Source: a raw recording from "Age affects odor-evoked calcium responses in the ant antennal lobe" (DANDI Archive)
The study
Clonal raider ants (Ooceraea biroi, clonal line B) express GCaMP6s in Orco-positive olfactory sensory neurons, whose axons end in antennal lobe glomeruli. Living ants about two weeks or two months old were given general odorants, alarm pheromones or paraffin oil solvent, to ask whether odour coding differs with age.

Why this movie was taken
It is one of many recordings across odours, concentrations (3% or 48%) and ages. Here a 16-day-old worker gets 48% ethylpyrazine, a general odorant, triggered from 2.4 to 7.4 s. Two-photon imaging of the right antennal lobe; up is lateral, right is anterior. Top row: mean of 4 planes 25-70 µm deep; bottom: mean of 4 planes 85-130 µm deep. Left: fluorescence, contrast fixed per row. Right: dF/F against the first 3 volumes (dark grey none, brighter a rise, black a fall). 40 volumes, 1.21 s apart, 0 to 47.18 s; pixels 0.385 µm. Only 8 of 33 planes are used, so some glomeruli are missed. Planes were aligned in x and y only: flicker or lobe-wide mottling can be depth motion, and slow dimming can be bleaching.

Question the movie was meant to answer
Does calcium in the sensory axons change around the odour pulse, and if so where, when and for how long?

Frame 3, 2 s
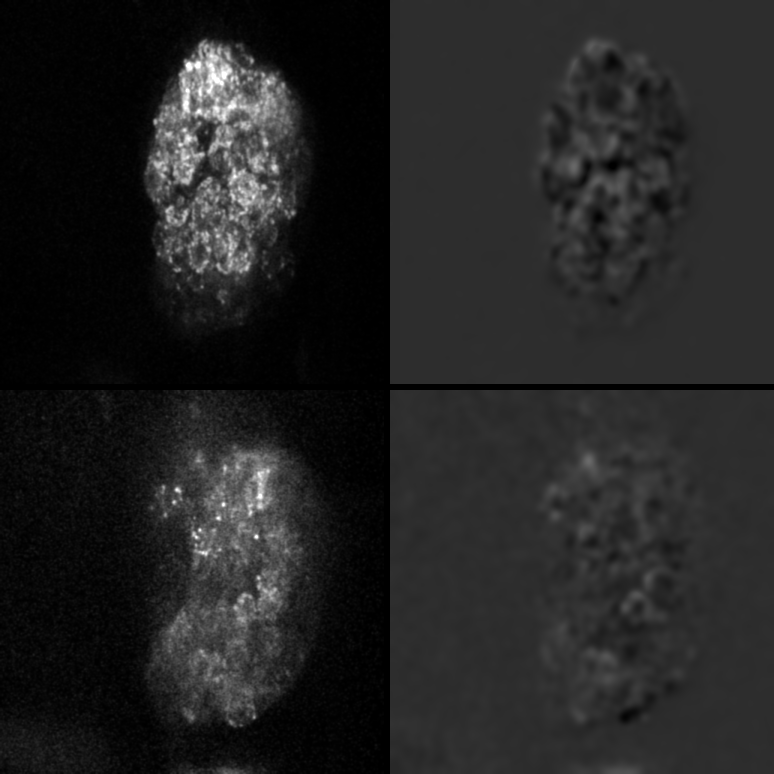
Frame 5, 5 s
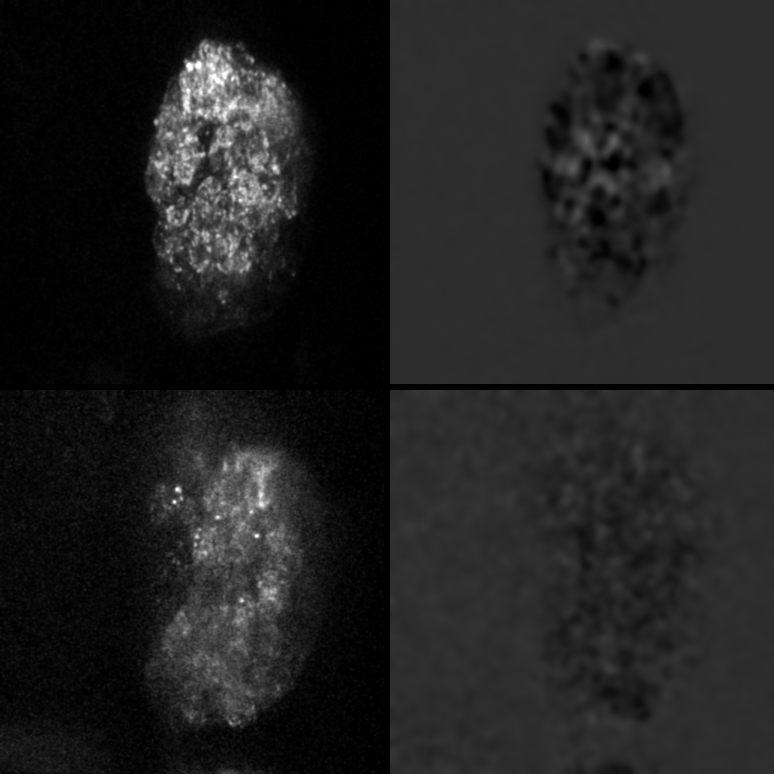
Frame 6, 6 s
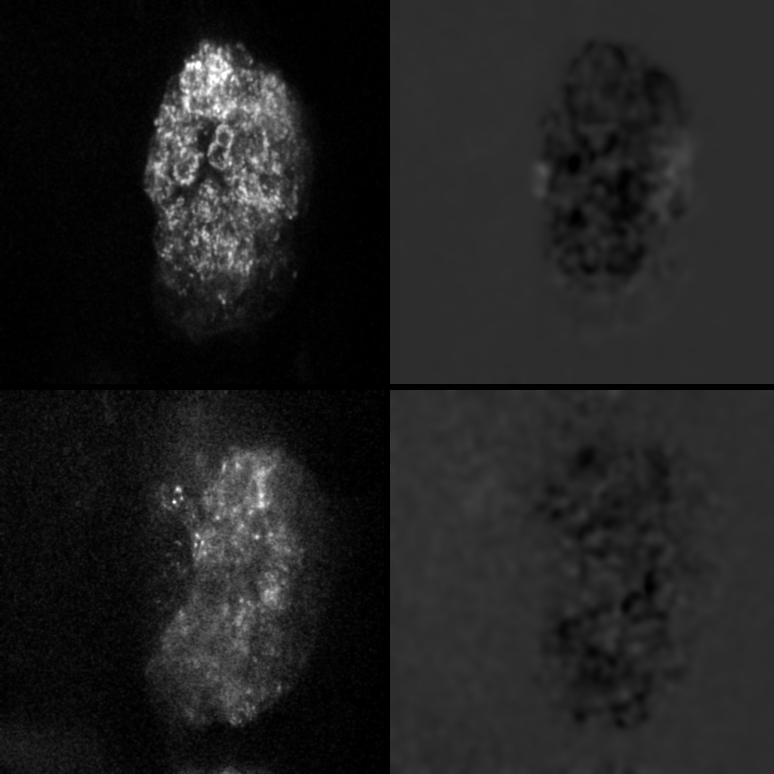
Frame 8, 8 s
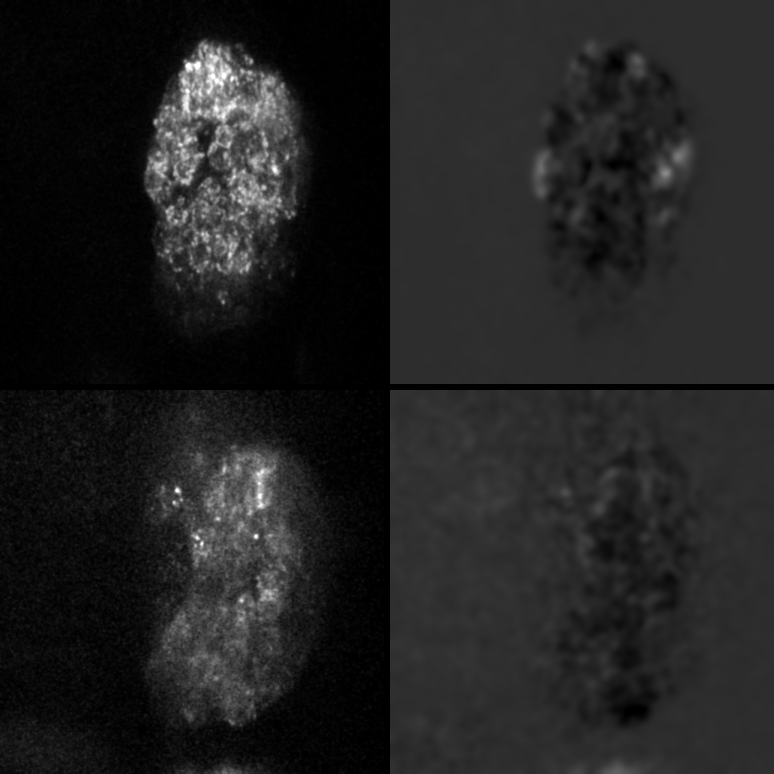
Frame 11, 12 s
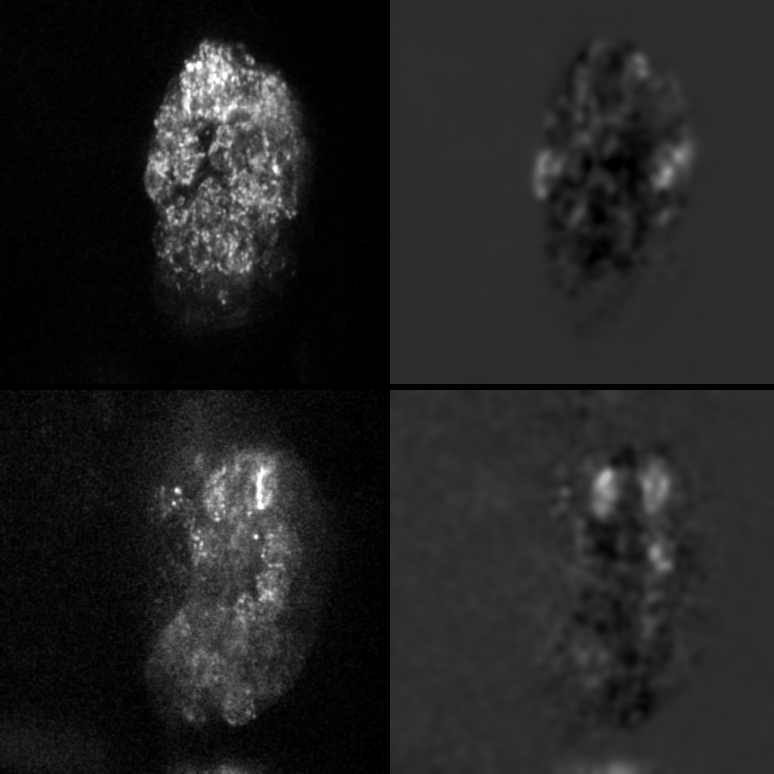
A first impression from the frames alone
Deep lateral glomeruli switch on together 3 to 4 s after the shallow flank terminals, after the nominal pulse has ended. Seen: pale flank sites appear in the shallow dF/F at 6 to 8 s, while the deep lateral end shows at most a faint arc at 8 s. Both deep ovals are visible at 10 s and stronger at 12 s, about 2 s after nominal valve closure. Inference: a single late arrival of vapour cannot give two onset times. Candidate causes are lower-affinity receptors waiting for odorant to accumulate, an offset response, or release from presynaptic inhibition. According to the notes, another trial in the same ant repeats the order for the flanks and the anterior oval.

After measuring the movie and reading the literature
Two ant smell-map regions switch on seconds apart
In two odour trials of one ant, some odour-sensing nerve endings responded at about 6 to 7 seconds and a deeper spot only at about 9.5 seconds; the cause was not tested, and a slowly changing odour puff read by unequally sensitive nerve cells is the simplest guess.

The cause cannot be settled here: vapour was not measured, and pulse length, matched dose and solvent trials were not available. What can be settled is the timing.

In this ant ethylpyrazine does not recruit its glomeruli together. Two shallow flank sites begin near 4.4 s and are half-risen at 6.6-6.7 s. Two deep lateral ovals stay flat, begin near 7.6 s and are half-risen at 9.4-9.9 s. A per-pixel map separates them likewise, and so do whole boxes without choosing pixels, with gaps of 2.6-3.6 s. Removing shared tissue motion leaves 2.6-3.4 s. None of 129 placebo boxes rises as much as 17%. Plane order accounts for under half a second; averaging four planes could blur onset but would not readily create this step.

The order of flanks then anterior oval holds in 2 of 2 trials of one ant; the posterior oval is clear in one. In the repeat, motion removal cuts the smallest gap to 1.8 s, and 13 of 223 placebo boxes exceed 17%. The two other ants do not establish it: in one, a deep site is no later than the flank after motion removal, and the other is dominated by motion. Nor is it a depth rule, since shallow lateral patches are also late.

The first reader was right that one transport delay cannot give two onsets. But 'after the pulse' refers to a valve. First responses lag it by about 2 s. With equal lag at closure, odour should leave after the ovals begin, by 0.7-2.2 s in 12 comparisons, although 3 intervals touch or cross zero. A glow of unknown source beside the lobe lasts past 10 s in 6 of 6 movies. I favour slowly changing odour read by receptor channels of unequal sensitivity or speed, at about 0.58. Against it, the glow is on a plateau when the ovals start, and fly response dynamics are reported as stable across concentration. An offset response keeps about 0.18 and release from inhibition about 0.10.

The source paper's analysis windows recognise late responses, but I found no onset comparison among ethylpyrazine glomeruli. The nearest opened paper, PMC5696509, shows neuron-specific fast and slow responses in flies; PMC5960692 shows frequent off responses in fly axons. What is left as new is a seconds-long stagger at particular ant sites, in one animal: a new case of a known kind.

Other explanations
1. Offset response to odour removal (about 0.18). For: ovals rise after nominal closure; off responses are common in fly sensory axons; the ovals' main rise (t50 9.4-10.0 s) is close to expected clearance. Against: if transport lag is equal at on and off, flank t10 + 5 s minus oval t10 is positive, medians 0.7-2.2 s over 12 comparisons, so ovals begin before clearance. But 3 of 12 intervals touch or cross zero by up to 0.2 s, and with zero lag (clearance at 7.4 s) the ovals' onset would fit. Disfavoured, not excluded.
2. Release from presynaptic inhibition (about 0.10). For: plausible. Against: no clear dip in the main posterior oval relative to its surround (+1 to +4% at frames 4-7); the main anterior oval is -2 to -3% at frames 5-7, within its baseline scatter of -4 to +5%. A terminal already silent need not dip, so not excluded; no pharmacology.
3. Second, slower chemical or residue (about 0.08): cannot be tested.
4. Imaging (about 0.06). Depth motion: gap survives removal. Projection and averaging: each row averages 4 of 33 planes, so a mean may mix glomeruli and misses 25 planes; this can blur onset or hide an early site but would not readily make discrete ovals flat and then steep. Plane order gives at most about 0.44 s. Excerpting: all volumes kept. A two-volume delay at 1.21 s sampling is coarse.

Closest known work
Nearest: PMC5696509 (opened, passages). Fly sensory-neuron calcium responses are fast or slow depending on the neuron-odorant pair; stimulus profiles measured by photoionisation differ by substance, and even a fast stimulus gave slow responses. Same: peripheral, neuron-specific timing. Differs: fly, 1 s pulses, shape and decay rather than a 2-3 s onset gap; Fig 3 title says dynamics are stable over concentration, which does not favour a pure dose account.
PMC5960692 (opened, passages): fly Orco axons, medians 25% on, 44% off, 27% prolonged. Same compartment; supports the offset rival.
PMC6147046 (opened, passages): latency varies with receptor and concentration, in milliseconds (3-55 ms).
PMC3325939 (opened, passages): diverse lobster receptor-neuron time courses.
PMC3499765, PMC11449909: abstracts only.
Left as new: a seconds-long staggered onset between particular ant glomerular sites, in two trials of one ant.

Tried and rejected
A general depth rule: rejected. Depth motion as cause of the gap: rejected in this ant, but it removes the order for one deep site in the 18-day ant. Late-pixel selection as cause: rejected with whole boxes. Noise hiding an early oval response: ovals -2 to +6% at frames 6-7. The 20-day ant's deep lateral spot as an early control: rejected, it jumps with motion. The nominal valve time as true exposure time: rejected. The medial deep patch gave no reliable rise with a crude ROI. One run failed part-way for lack of deep placebo boxes and was rerun. Ethanol oval fits had zero amplitude. My earlier draft said five glow traces had been fitted; a check had four, and all six are now fitted.

